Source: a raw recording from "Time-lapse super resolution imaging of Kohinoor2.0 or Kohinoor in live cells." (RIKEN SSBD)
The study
The authors image live cells expressing the photoswitchable green fluorescent protein Kohinoor or its engineered variant Kohinoor2.0 on a SPoD-OnSPAN microscope, which reconstructs super-resolved images from polarization-modulated exposures at about 1 W/cm2.

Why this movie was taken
It is one of eight short actin series comparing the two proteins, four cells each, chosen for similar expression of co-expressed mCherry (not shown). This live COS7 cell (African green monkey kidney line) expresses mCherry-P2A-LifeAct-Kohinoor, the original protein and the reference. Greyscale is reconstructed LifeAct-Kohinoor fluorescence on actin filaments. No drug or stimulus is recorded. Each image was computed from 18 exposures taken in 6 s (488 nm excitation and on-switching, 405 nm off-switching). The cell was imaged every 3 min, but only 5 frames are kept, 1 h apart (0 to 4 h) according to the archive; the file has no acquisition times. Single filaments cannot be reliably followed across these gaps. The field is 10.2 µm wide (0.02 µm per pixel), part of a cell. Contrast is fixed and shared by all eight cells (gamma 0.55), without bleach or drift correction, so brightness changes can reflect bleaching or focus as well as actin.

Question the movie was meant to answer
Over hours of repeated super-resolution imaging, how do the LifeAct-Kohinoor signal and the visible actin structures compare from one time point to the next?

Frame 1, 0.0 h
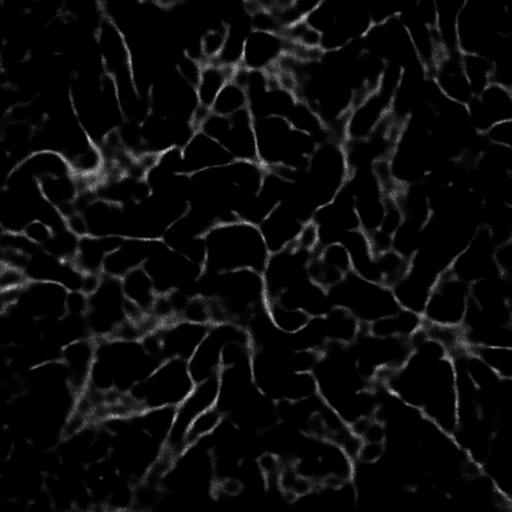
This part of the COS7 cell is held up by a loose actin meshwork, which LifeAct-Kohinoor makes visible. LifeAct is a 17-residue peptide that binds filamentous actin weakly and, in other work, exchanges within seconds, so the signal on a structure depends on both how much filament is there and how much fluorescent probe the cell still has. In cells generally, actin filaments are nucleated, crosslinked, pulled by myosin II and severed within seconds to minutes, so a network can keep its character while its filaments are replaced. Kohinoor is switched on and excited by 488 nm light and switched off by 405 nm, and each image costs it repeated cycles. The experiment asks whether signal and visible actin survive hours of this, with the original protein as reference.

At the start the probe is clearly fluorescent and filament-bound. Thin, often curved strands, probably bundles, join at branch points and star-like nodes, enclose small rings, and merge into hazier patches that are probably denser mesh too fine to resolve. Long parallel stress fibres do not dominate, so this is probably cortical actin near a cell surface. The dark gaps may still hold sparse filaments, because reconstruction can suppress weak signal.

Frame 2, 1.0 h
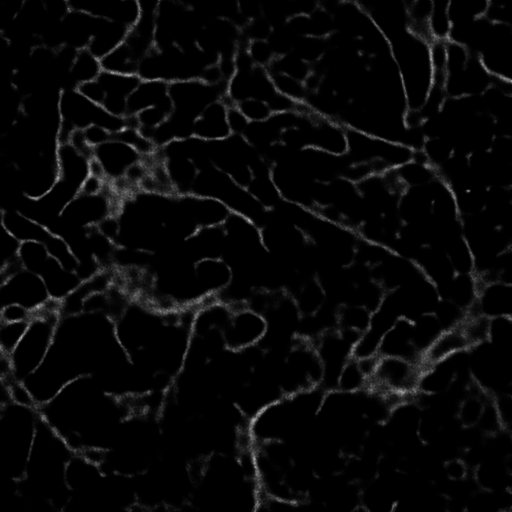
Over this hour the cell has rebuilt its actin meshwork and thinned it, most of all in the middle of the field. Almost no strand from the start can be matched now, yet the network still consists of curved strands, branch points, small rings and hazy dense patches. Such replacement fits continual nucleation, severing and myosin-driven rearrangement, although drift or a slightly different focal plane could contribute, and an hour's gap hides the route. Two hazy patches lie roughly where dense mesh lay before in the same flank of the field. They may be longer-lived hubs, or mesh re-formed nearby.

Mid-field, the shorter, more branched pieces and hazy mesh have given way to a few longer, gently curved strands, perhaps because filaments were bundled or drawn taut. That area has lost about two-thirds of its LifeAct-Kohinoor signal, while the flank with the patches has kept about nine-tenths, so actin there was probably lost, moved or left the focus; even bleaching would not be so local.

LifeAct-Kohinoor still outlines fine filaments after about 20 imaging rounds, but the field as a whole has lost about a third of its signal. Less strand is visible, and typical thin strands are about a fifth dimmer and slightly grainier. Some loss of switchable probe is therefore likely on top of the actin change, though less actin in focus would look similar.

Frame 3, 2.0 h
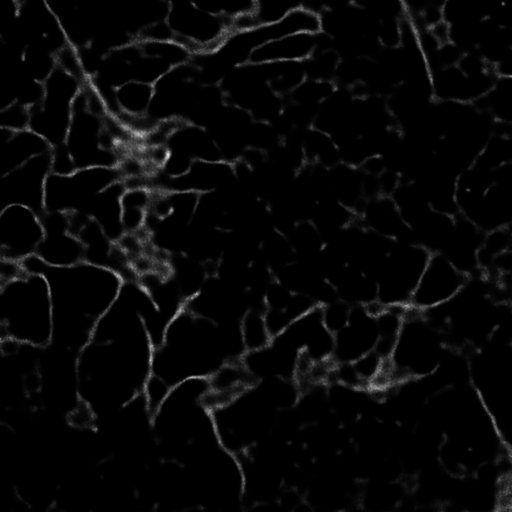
The cell has again replaced nearly all its fine actin strands, but the dense mesh keeps reappearing in the same neighbourhoods, and in one flank it has grown stronger. Two hazy patches still occupy the flank noted earlier, and another lies close to the lower hub on the opposite side. The upper patch has shifted by about 1 µm and is now much brighter at its core, and signal across the flank is up by a third to a half. Extra filament there, through nucleation or gathering of mesh, would explain a local rise, as would better focus. Outlines and small openings have changed, so these are probably favoured sites of nucleation or crosslinking where filaments turn over, though an hour's gap cannot prove continuity.

The long, curved bundles that crossed the middle of the field at 1 h are gone. Short, faint pieces remain there, so that bundling was temporary. Because the middle thins further while the flank brightens, uniform bleaching cannot explain the pattern; disassembly, movement of bundles away or a tilt in focus could.

Small, bright arcs now edge rings in and just below the upper hub, perhaps compact actin around membrane pits or vesicles. LifeAct-Kohinoor therefore still reports filaments well after about 40 rounds: the whole field is only about 5% dimmer than at 1 h, and typical thin strands are no dimmer.

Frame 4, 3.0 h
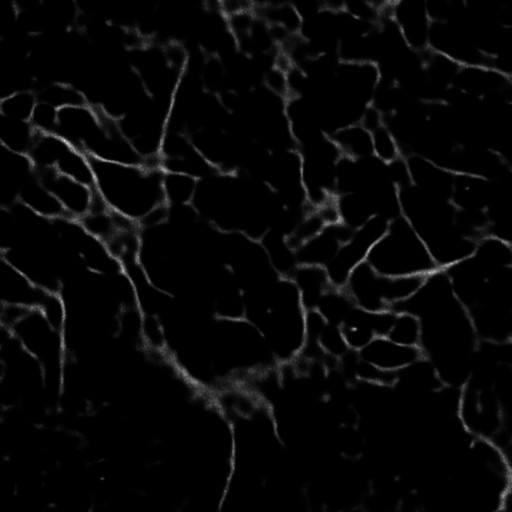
The cell has now dismantled the two dense actin hubs that persisted in one flank. Where they sat, smooth bundles meet at small nodes around open, micrometre-scale meshes, with only a little haze left between them. This weakens my earlier idea that both hubs marked lasting favoured sites. Crosslinking and myosin II pulling could gather fine mesh into bundles, but disassembly and fresh assembly, or drift and a focal shift, could look the same. The network has also begun to lose its random layout: more strands now share one oblique direction, although many branches still link them.

A hazy patch still lies near the lower hub, now joined to a long bundle from that flank and to a curved strand on the other side. Together they border a sparsely labelled gap almost 3 µm across. On the opposite side, a cluster of rings now occupies the area of another dense patch. Mid-field, which held only faint pieces an hour ago, has regained strands and a small hub, and its signal has roughly tripled while the flank has dimmed. The visible actin has thus been redistributed, by local assembly, movement or a change in focus.

LifeAct-Kohinoor still resolves thin strands after about 60 rounds, and typical strands are no dimmer than at 2 h. The brightest spots vanished with the hubs, so their loss does not by itself indicate bleaching.

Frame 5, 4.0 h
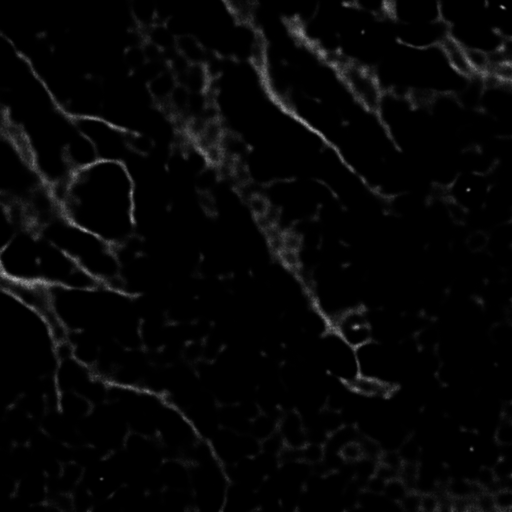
The cell has carried the shared alignment much further, turning a partly aligned mesh into several long actin tracts that run roughly parallel across the field. They keep the oblique direction that strands had begun to favour at 3 h, in every quarter of the field, so this extends a change already under way. Bundles several micrometres long now lie alongside elongated bands of hazy, fine mesh, while the ring cluster and the lower hub have gone. Directional tension could do this, with myosin II and crosslinkers drawing filaments together; in human osteosarcoma cells, myosin II pulses do reorganise cortical mesh into bundles (PMC7877910). Cell movement or a new focal plane could also explain so broad a change.

The cell also shows less actin here: visible strand length is down by about a third in the hour. Faint, small-ringed mesh now shows in the lower, formerly sparse region. It may be newly assembled or newly focused cortex, though weak reconstructed texture could mimic some of it. The bright point inside the small ring near one tract's end was at nearly the same place at 3 h, as were other specks, so it is probably a camera artefact rather than actin.

LifeAct-Kohinoor still resolves fine strands after about 80 rounds, and the main bundles are about as bright as at 3 h. The field's total signal has fallen by about a quarter chiefly because fewer strands are visible. Usable probe therefore remains, while the actin beneath it has changed greatly.

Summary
LifeAct-Kohinoor labels filamentous actin in part of a COS7 cell, probably the cortex. In cells generally, such networks are continually nucleated, severed, crosslinked and pulled by myosin II, and LifeAct itself binds weakly and only briefly, so signal reflects both filament amount and usable probe. At 0 h the cell had a loose, randomly oriented mesh of curved strands, star-like nodes, small rings and hazy, denser hubs. By 1 h almost no strand could be matched, and mid-field had thinned sharply to a few longer bundles, yet dense mesh stayed in one flank. By 2 h those bundles had given way to short, faint pieces, while the flank mesh brightened. By 3 h that flank held smooth bundles around open meshes, mid-field had regained strands, a hazy patch bordered a large, sparsely labelled gap, and strands had begun to share one direction. By 4 h long, roughly parallel tracts and elongated hazy bands in that same direction had replaced the linked mesh. Turnover and contractility could explain this sequence, but drift, cell movement and focal change remain possible, and neither force nor turnover was measured.

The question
The movie answers this partly. LifeAct-Kohinoor still outlines fine strands at 4 h, after about 80 rounds. With the display gamma undone, the field's mean signal falls to about 67, 64, 58 and 45% of its starting value at 1, 2, 3 and 4 h. Typical thin strands dim by about a fifth in the first hour and then hold steady, so most of the later fall comes from less visible strand, whose length drops to about 40% of its start. The visible actin also changes form: nearly all strands differ at every step, the mesh starts to align at 3 h, and parallel tracts dominate at 4 h. Local gains at 2 h in the flank and 3 h mid-field cannot be bleaching. Because different structures are compared without bleach, drift or focus correction, and reconstruction may hide weak strands, probe loss still cannot be separated from actin change. Sister Kohinoor cells vary widely: two keep only about a tenth of their signal by the last frame, while another first brightens. This single cell therefore cannot show how Kohinoor compares with Kohinoor2.0, or whether imaging altered the cell.

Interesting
First, dense mesh recurred in one flank from 0 to 2 h, brightened at 2 h and was gone by 3 h. It could mark a temporary zone of nucleation or crosslinking that outlives its filaments; in HeLa cortex, star and aster patterns depend mainly on Arp2/3 rather than myosin (PMC5316839). Confidence is low to moderate; the 3-min frames, with labelled Arp2/3 and Arp2/3 or formin inhibition, would test continuity and cause.

Second, the alignment that begins at 3 h and dominates by 4 h could reflect directional tension, cell movement or accumulated light stress. Myosin II pulses can reorganise cortical mesh into bundles (PMC7877910). The change is clear, its cause is not. Myosin II imaging, blebbistatin, focus-locked z-stacks and cells imaged only at 0 and 4 h would separate these.

Third, rings about half a micrometre across recur, some with bright arcs at 2 h and one isolated in faint mesh at 4 h. They could be actin around pits or vesicles, or simply mesh openings or reconstruction texture. Confidence is low; co-imaging clathrin, caveolin and endosome markers, plus an independent super-resolution method, would help.

